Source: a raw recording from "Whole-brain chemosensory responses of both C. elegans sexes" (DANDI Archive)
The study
Adult C. elegans hermaphrodites and males (NeuroPAL strain with GCaMP6s in all neuronal nuclei) are held in a U-shaped microfluidic trap so that head and tail share one field of view. Food, pheromone, odour, salt, osmotic and toxic cues are flowed past the nose in random order, each for 15 s followed by 45 s of buffer, to compare chemosensory responses across the brain between the sexes.

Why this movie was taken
It is one recording of many, not chosen for what it shows, so it may be uneventful. One adult male (20221014_m4) receives 450 mM NaCl from 15.0 to 30.1 s, the first presentation of this stimulus in the recording, with buffer before and after. Left panel: whole field, head on the left (nose up), tail on the right, mid-body out of view; green is GCaMP6s (brighter means more calcium), magenta a calcium-insensitive red marker of neuronal nuclei. Right panel: the same head enlarged 2x, GCaMP6s alone in gray. Specks along the body can be gut autofluorescence. There are 160 frames over 59.77 s; left-panel pixels are 0.4 µm. Each frame is a maximum projection of 23 smoothed planes, so depth is lost; contrast is fixed, and motion and bleaching are uncorrected.

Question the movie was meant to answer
Does calcium in head or tail neuronal nuclei change around the salt delivery, and if so, where and when?

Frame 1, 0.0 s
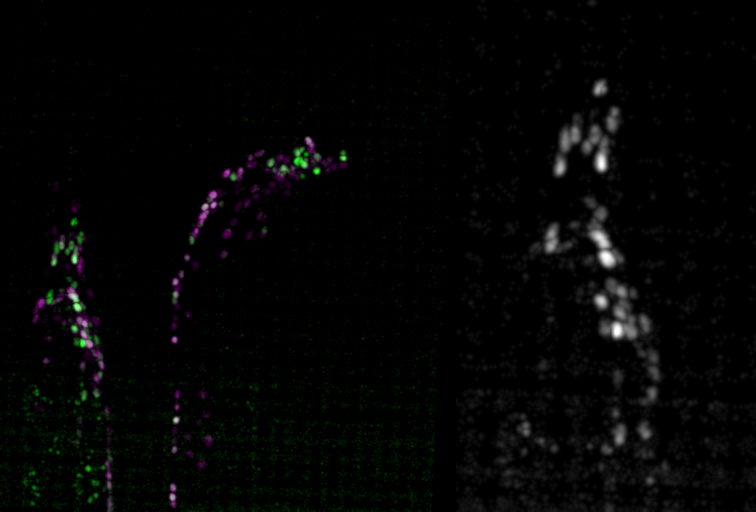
This male's nervous system is viewed at its two ends. In the head, ganglia surround the pharynx and nerve ring, and a ventral cord of motor neurons runs back from them. In the tail, the preanal, lumbar and male-specific ray and cloacal neurons serve mating. Amphid sensory neurons have their cell bodies behind the nerve ring but sample chemicals through endings at the nose. In other work, ASEL responds to rising salt and ASER to falling salt, while ASH detects harmful hyperosmolarity. At 450 mM, NaCl should challenge both salt and osmotic sensing, with interneurons passing the signal toward motor circuits, probably for avoidance. Nuclear GCaMP6s reports the slower calcium that follows such activity.

The animal is now in buffer, 15 s before salt. Calcium signal is uneven: a few nuclei in the anterior group, behind the probable nerve-ring gap and in the more posterior head cluster far outshine their neighbours, while in the tail a tight group near the tip is strongest. Many other nuclei show mainly the red marker. The bright cells may be tonically active, or may simply express more sensor; one frame cannot separate these. Specks along the body are probably gut granules, and no nucleus can be named by position alone.

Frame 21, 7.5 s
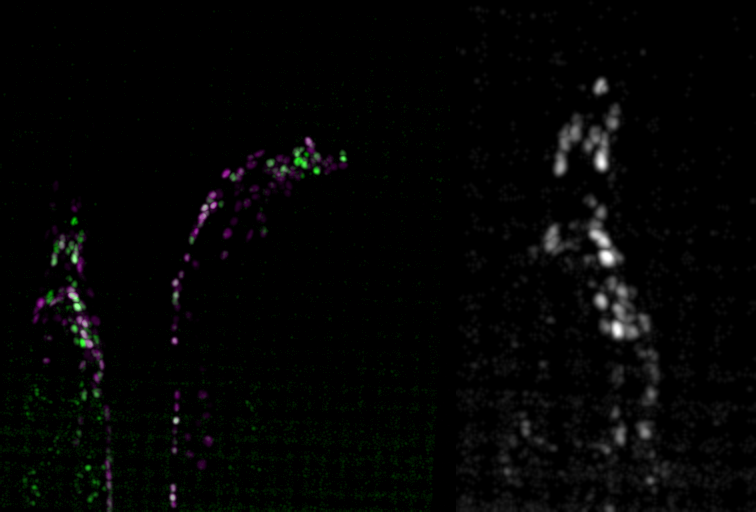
The male's nervous system holds a steady baseline in constant buffer. The same nuclei stay brightest in the anterior group, behind the nerve ring, in the posterior head cluster and near the tail tip. None shows a rise or fall that clearly exceeds the flicker between frames, and the slight dimming of some ventral cord nuclei is too small to separate from bleaching or noise.

With no change in salt, the ASE neurons have little to report, since in other work they respond mainly to changes in concentration. Immobilised worms can also switch spontaneously between brain-wide activity states, but often over tens of seconds, so 7.5 quiet seconds do not mean the circuits are silent. Slow nuclear calcium would also smooth over brief activity. The persistence of the bright nuclei fits either sustained calcium or high sensor expression, so that ambiguity remains. The stable pattern gives a useful reference for the salt pulse.

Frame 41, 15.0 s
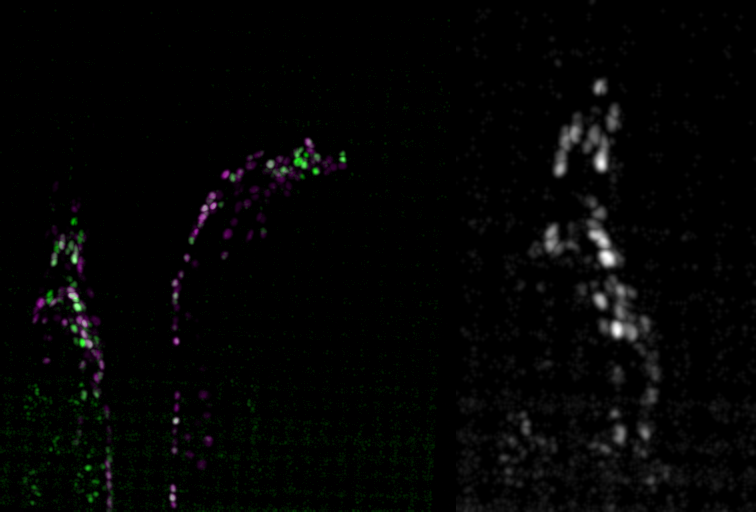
The male's nervous system reaches the scheduled salt switch still near its buffer baseline. From 7.5 to 15.0 s, the same nuclei in the anterior group, behind the nerve ring, in the posterior head cluster and near the tail tip keep their relative brightness, with no clear sign of a spontaneous brain-wide switch. One nucleus near the start of the ventral cord is less steady: its GCaMP6s falls by about a third between 9 and 13 s, but its calcium-insensitive red marker falls with it and is already climbing again by 14 to 15 s. A calcium change would not move the red marker, so a small movement of the body through the imaged depth is the likelier cause.

The current frame coincides with the start of delivery, so its lack of response says nothing yet about salt sensitivity. The new solution must still reach the nose and enter the amphid openings, and calcium must then build up in the nuclei, probably adding a short delay. The steady signal of most nuclei makes a later change easier to judge, but only where the red marker stays steady too, and a single trial cannot rule out coincidence.

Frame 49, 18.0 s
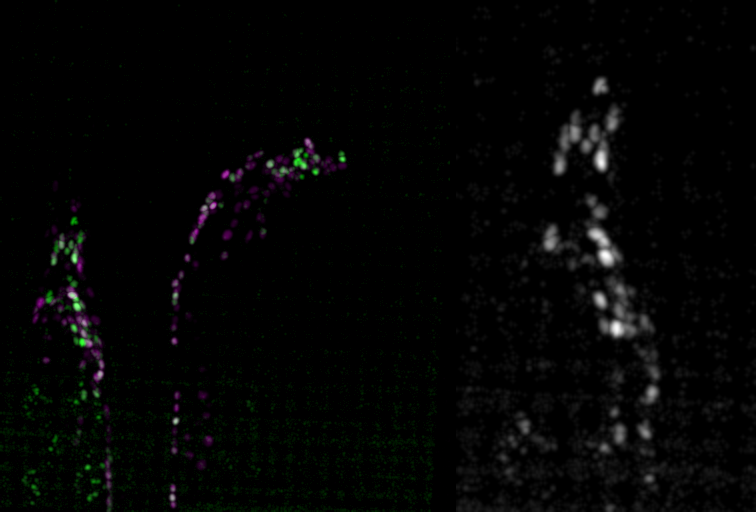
The male's head begins to shift in depth about 1 to 3 s after the salt switch, and this produces what looks like the first response. One nucleus in the line running back from the posterior head cluster, toward the ventral cord, roughly triples its GCaMP6s signal between about 14 and 18 s, most steeply from 16.5 s. Its red marker rises over the same seconds by at least fourfold, and that marker does not report calcium. The nucleus, or a bright neighbour beside it, is therefore probably moving into view, and a real calcium rise on top of that cannot be separated out. Its position suits a retrovesicular ganglion or anterior cord neuron.

At the same time the red marker begins to fade in the chain behind the nerve ring and in the posterior head cluster, as expected if these cells start to leave the imaged depth. The brightest nuclei there lose little GCaMP6s yet, and the tail-tip group shows no clear change. The shift could be the animal's own movement, a mechanical effect of the switch in flow, or drift. No sensory response is visible through it.

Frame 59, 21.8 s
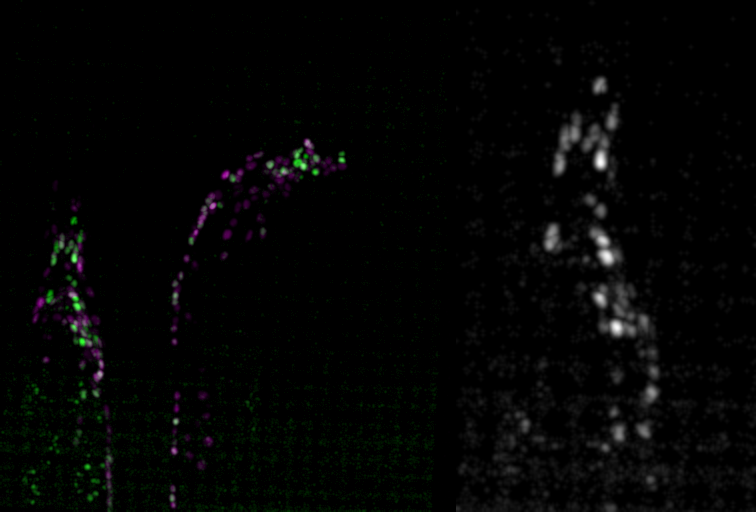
The male's head and posterior ventral cord are now shifting together, and the signal changes follow that movement. The neuron near the start of the ventral cord stays bright from 18.0 to 21.8 s, but its red marker stays raised as well, so the plateau does not show sustained activity.

The anterior nucleus of the bright chain behind the nerve ring fades to little more than half its starting GCaMP6s signal, and its red marker fades too. Several nuclei in the posterior head cluster do the same. The bright nuclei further along the chain lose less GCaMP6s while their red marker drops by about half. Bleaching would not strike these cells and spare their neighbours, and inhibition would leave the red marker alone, so the cells are probably sliding out of the imaged depth. In other work a salt increase lowers ASER calcium (PMC6333676), but nothing here can be read that way.

Along the tail-side cord, several nuclei drop to about half in both signals, while one brightens in both. The tail-tip group is largely steady. Head and tail are thus moving at the same time, which points to the whole body or the focus and not to one circuit.

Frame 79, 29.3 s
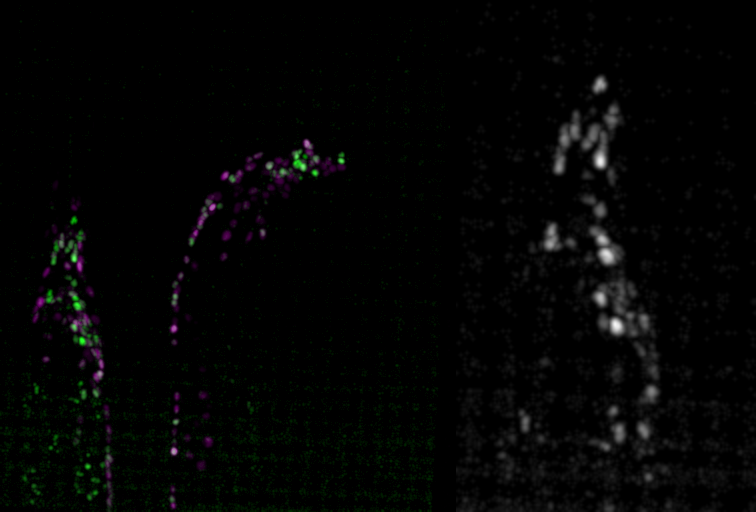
Late in the salt pulse, the male's body keeps shifting at both ends, and this hides most of the information about calcium. The front of the chain behind the nerve ring falls to about a third of its starting GCaMP6s signal, and several posterior head nuclei to less than half. Their red marker falls as far or further, so many of these cells have probably left the imaged depth. The neuron near the start of the ventral cord stays bright, then eases by about a fifth by 29.3 s, again with its red marker, so adaptation need not be involved.

On the tail side, neighbouring ventral cord nuclei change in opposite directions. Some almost vanish while others brighten two- to threefold or appear where almost no GCaMP6s was visible, each with a matching change in the red marker. Such an exchange between neighbours suits a roll or tilt of the cord.

The brightest posterior head nucleus and the tail-tip group largely hold. A strong ASH response would be expected at this concentration from other work (PMC8429449), but no head nucleus rises on its own. Overlap and movement could hide it, so this is not evidence that ASH is silent.

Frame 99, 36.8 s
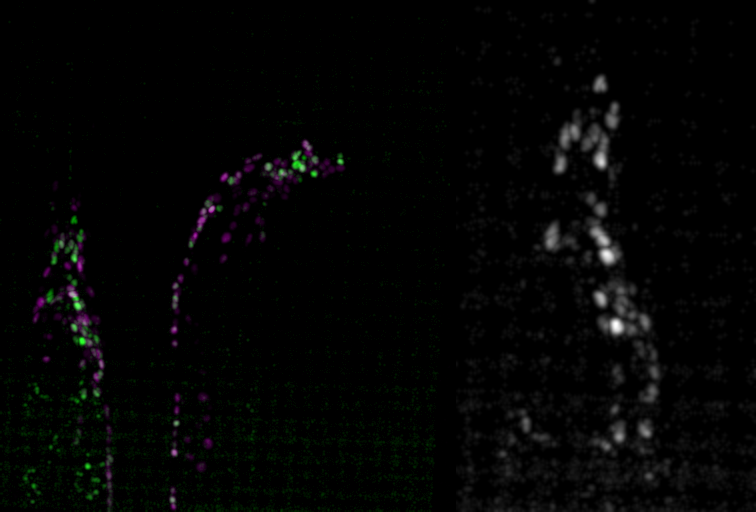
Salt left the channel at about 30.1 s, and the male's body reaches its furthest shift near 32 s, then begins to return at about 34 s. The neuron near the start of the ventral cord loses its raised signal through this period and is back near its pre-salt level by 36.8 s. Its red marker falls by more than half over the same seconds, so it is probably moving out of view again, and its timing around the salt pulse cannot be taken as a salt-linked drive.

The front of the bright chain behind the nerve ring stays at about a third of its starting level until about 34 s, then climbs quickly to about two thirds or more by 36.8 s as its red marker returns. That is recovery of position, not release from inhibition. Nuclei of the tail-side cord start to reverse at the same time.

In other work ASER is excited by falling salt (PMC6333676), yet no head nucleus shows a rise after removal that its red marker does not share. The brightest posterior head nucleus and the tail-tip group hold. The paired cells opposite the chain are almost unchanged, with one about a tenth dimmer.

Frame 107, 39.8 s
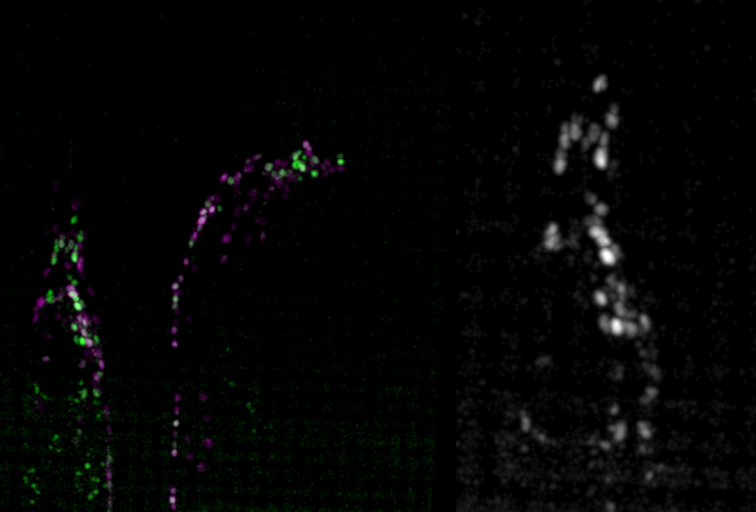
The male's head and ventral cord swing back toward their starting position, and most neurons that had faded during salt reappear. Between 36.8 and 39.8 s, the front of the chain behind the nerve ring climbs to nearly its starting GCaMP6s level, and the nuclei around the brightest posterior head nucleus roughly double. Their red marker returns with them, so this is a return into view and not a wave of activity after salt removal. The brightest posterior head nucleus itself barely changes.

The neuron near the start of the ventral cord stays at its low, pre-salt level and does not rebound. Tail-side cord nuclei reverse as well: those that vanished come back, and those that had brightened fade.

An isolated nucleus behind the head ganglia, opposite the cord line, stays faint. Its GCaMP6s flickers from frame to frame around a level only slightly above that before salt, so no separate late response can be claimed. The tail-tip group holds steady. Since both ends recover at once, a body-wide movement or refocusing explains the interval better than any off-response.

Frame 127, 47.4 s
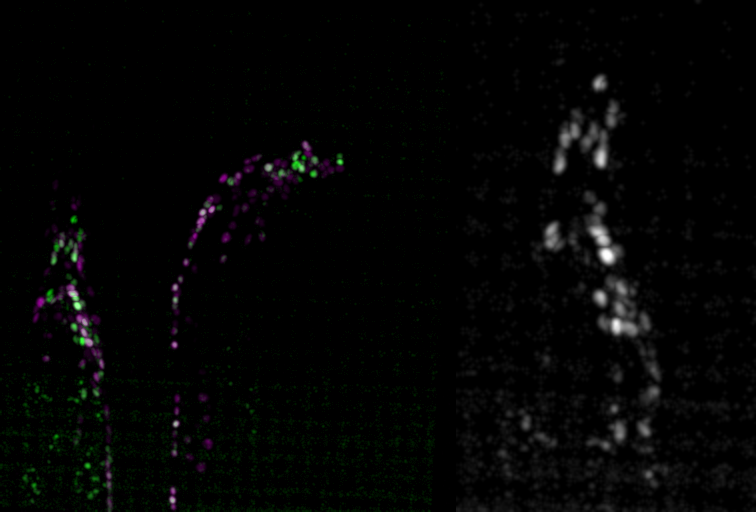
The male's nervous system is back near its starting arrangement, 10 to 17 s after salt removal, with no clear new calcium response in the head. The front of the chain behind the nerve ring is at its pre-salt level by about 41 s and stays there, and the posterior head nuclei finish recovering over the next few seconds. Their red marker has returned too, so losing these cells during salt was probably a matter of position.

The neuron near the start of the ventral cord remains dim in both signals and does not rebound. Its single rise and fall bracketed the salt pulse, but so did the rise and fall of its red marker, which leaves little reason to read it as salt-linked drive.

The isolated nucleus behind the head ganglia only flickers weakly. The brightest posterior head nucleus holds, and the tail-tip group loses a little signal, as bleaching would. With the cells back in view, a strong ASER off-response might now have been visible, but overlap could hide a modest one, and the seconds just after removal were obscured by the shift.

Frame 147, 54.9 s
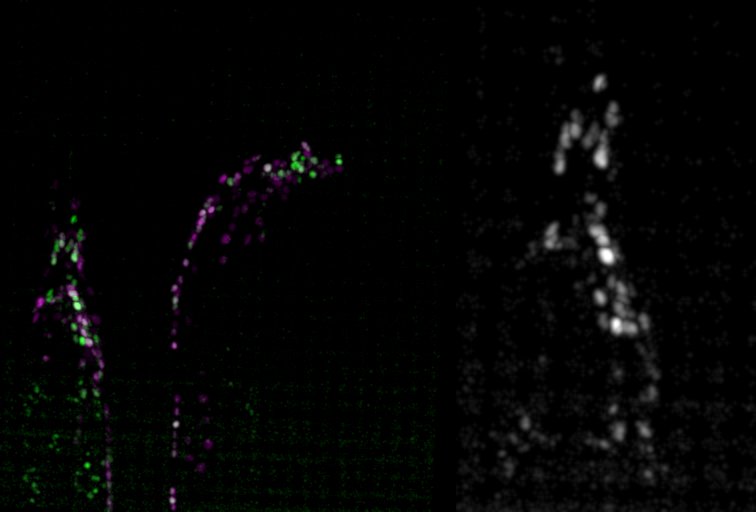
The male's nervous system stays near its late buffer baseline, 17 to 25 s after salt removal. The neuron near the start of the ventral cord remains dim and shows no second bout. That does not favour a link to salt, because its earlier bright period was shared by the red marker.

One nucleus just anterior to the tail-tip group does brighten, gaining more than half in GCaMP6s from about 47 s to a peak near 52 s. Its red marker at least doubles in the same seconds, so it is probably drifting into view and is not a late response in the tail.

The paired cells opposite the bright chain and a nucleus at the front of the posterior head cluster end slightly dimmer. Both declines are small and gradual, so bleaching or a slight shift in overlap explains them as well as falling calcium would. The brightest posterior head nucleus and the brightest cell behind the nerve ring stay close to their starting levels, while tail-tip cells have lost a little gradually. This suggests that high sensor expression or tonic calcium, not salt-evoked activity, sets their brightness.

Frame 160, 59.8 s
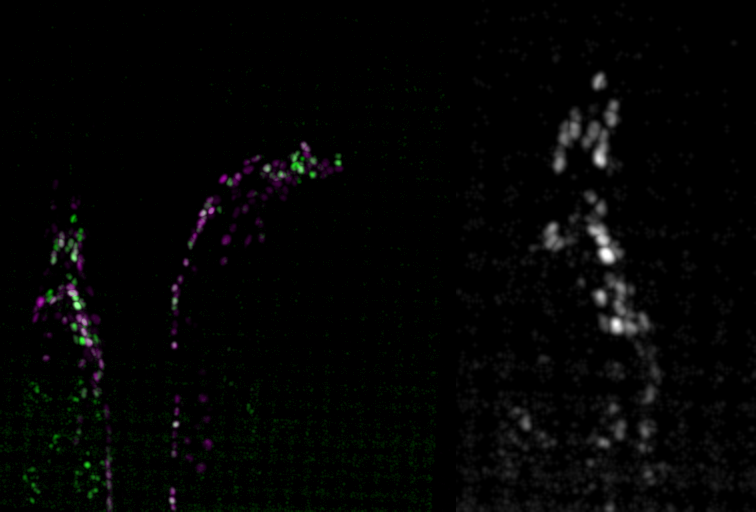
The male ends the recording at its buffer baseline, almost 30 s after salt removal, with no new sustained calcium change in head or tail. The neuron near the start of the ventral cord stays dim, and the brightest nuclei behind the nerve ring and in the posterior head cluster hold. The nucleus near the tail-tip group that had brightened eases again along with its red marker, as expected if it moves back out of view. The paired cells opposite the chain finish 10 to 20% below their starting level with a steady red marker, a slow decline that fits bleaching. Tail-tip cells show similar or slightly larger losses.

Over the whole minute, the largest changes come from one slow shift of the body through the imaged depth, at head and tail together. It starts about 1 to 3 s after salt onset, peaks near 32 s and is mostly undone by 40 s. The cord neuron's rise and the chain's dimming both follow the red marker through this shift, so neither is a secure calcium response. No ASE or ASH response can be identified or excluded. Repeated trials and red-normalised traces from named neurons, followed in three dimensions, would be needed.

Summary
In a male worm, amphid sensory neurons sample chemicals at the nose and pass signals through nerve-ring interneurons to motor circuits. Nuclear GCaMP6s reports the slower calcium that follows activity; the red marker does not report calcium. In buffer, most neurons held a steady pattern until salt arrived at 15.0 s. From about 16 to 18 s the body then shifted slowly in depth, at head and tail together. The shift was greatest near 32 s, began to reverse at about 34 s, and was largely undone by 40 s.

The visible signal changes follow this shift. One neuron near the start of the ventral cord roughly tripled its GCaMP6s between 14 and 18 s and returned to its low level by 37 s, while its red marker rose at least fourfold and fell again. The front of the chain behind the nerve ring fell to about a third and recovered by about 41 s, and several posterior head and tail-side cord nuclei fell to less than half and largely recovered, again with the red marker. The brightest posterior head nucleus and the tail-tip group were largely steady apart from slow losses like bleaching.

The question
No calcium change that can be credited to salt is shown. GCaMP6s signals do change around delivery, mainly from 16 to 40 s, in the posterior head, the chain behind the nerve ring and the ventral cord at both ends (compare 15.0, 18.0, 29.3, 32.3 and 41.0 s). But of 78 measurable spots carrying the red marker, all 23 that changed by more than 35% in that window changed with it. Displayed red is capped in the brightest nuclei, so a calcium change added to the movement cannot be ruled out. Other work finds strong ASH responses at 300 and 500 mM NaCl (PMC8429449) and an ASER response to falling salt (PMC6333676). Here, overlapping, unnamed and moving nuclei mean that an ASE or ASH response can be neither identified nor excluded.

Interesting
1. Head and tail shifted together during salt and returned 4 to 10 s after it left. This could be an attempted escape, osmotic shrinkage, or a mechanical effect of flow or focus. Slow shifts also occur in other animals of the dataset given food or odour, one of them starting before its odour arrived, so salt is not needed for them. Confidence in the shift is high, in any salt cause low. Tracking nuclei in three dimensions across salt, buffer-only and paralysed trials would test it.

2. The neuron near the start of the ventral cord is a good example of movement resembling a response. Its red marker was already climbing just before the salt switch. Red-normalised tracking (as in PMC5436637) of the NeuroPAL-identified cell over repeated pulses would show whether any calcium rise remains.

3. On the tail side, neighbouring cord nuclei exchanged brightness: one nearly vanished as the next appeared, peaking near 32 s. The one that appeared gained proportionally more GCaMP6s than displayed red marker, but its red reached the display cap. Motor neuron activity added to a body roll is therefore possible but unproven. Uncapped traces from the raw volumes would decide.

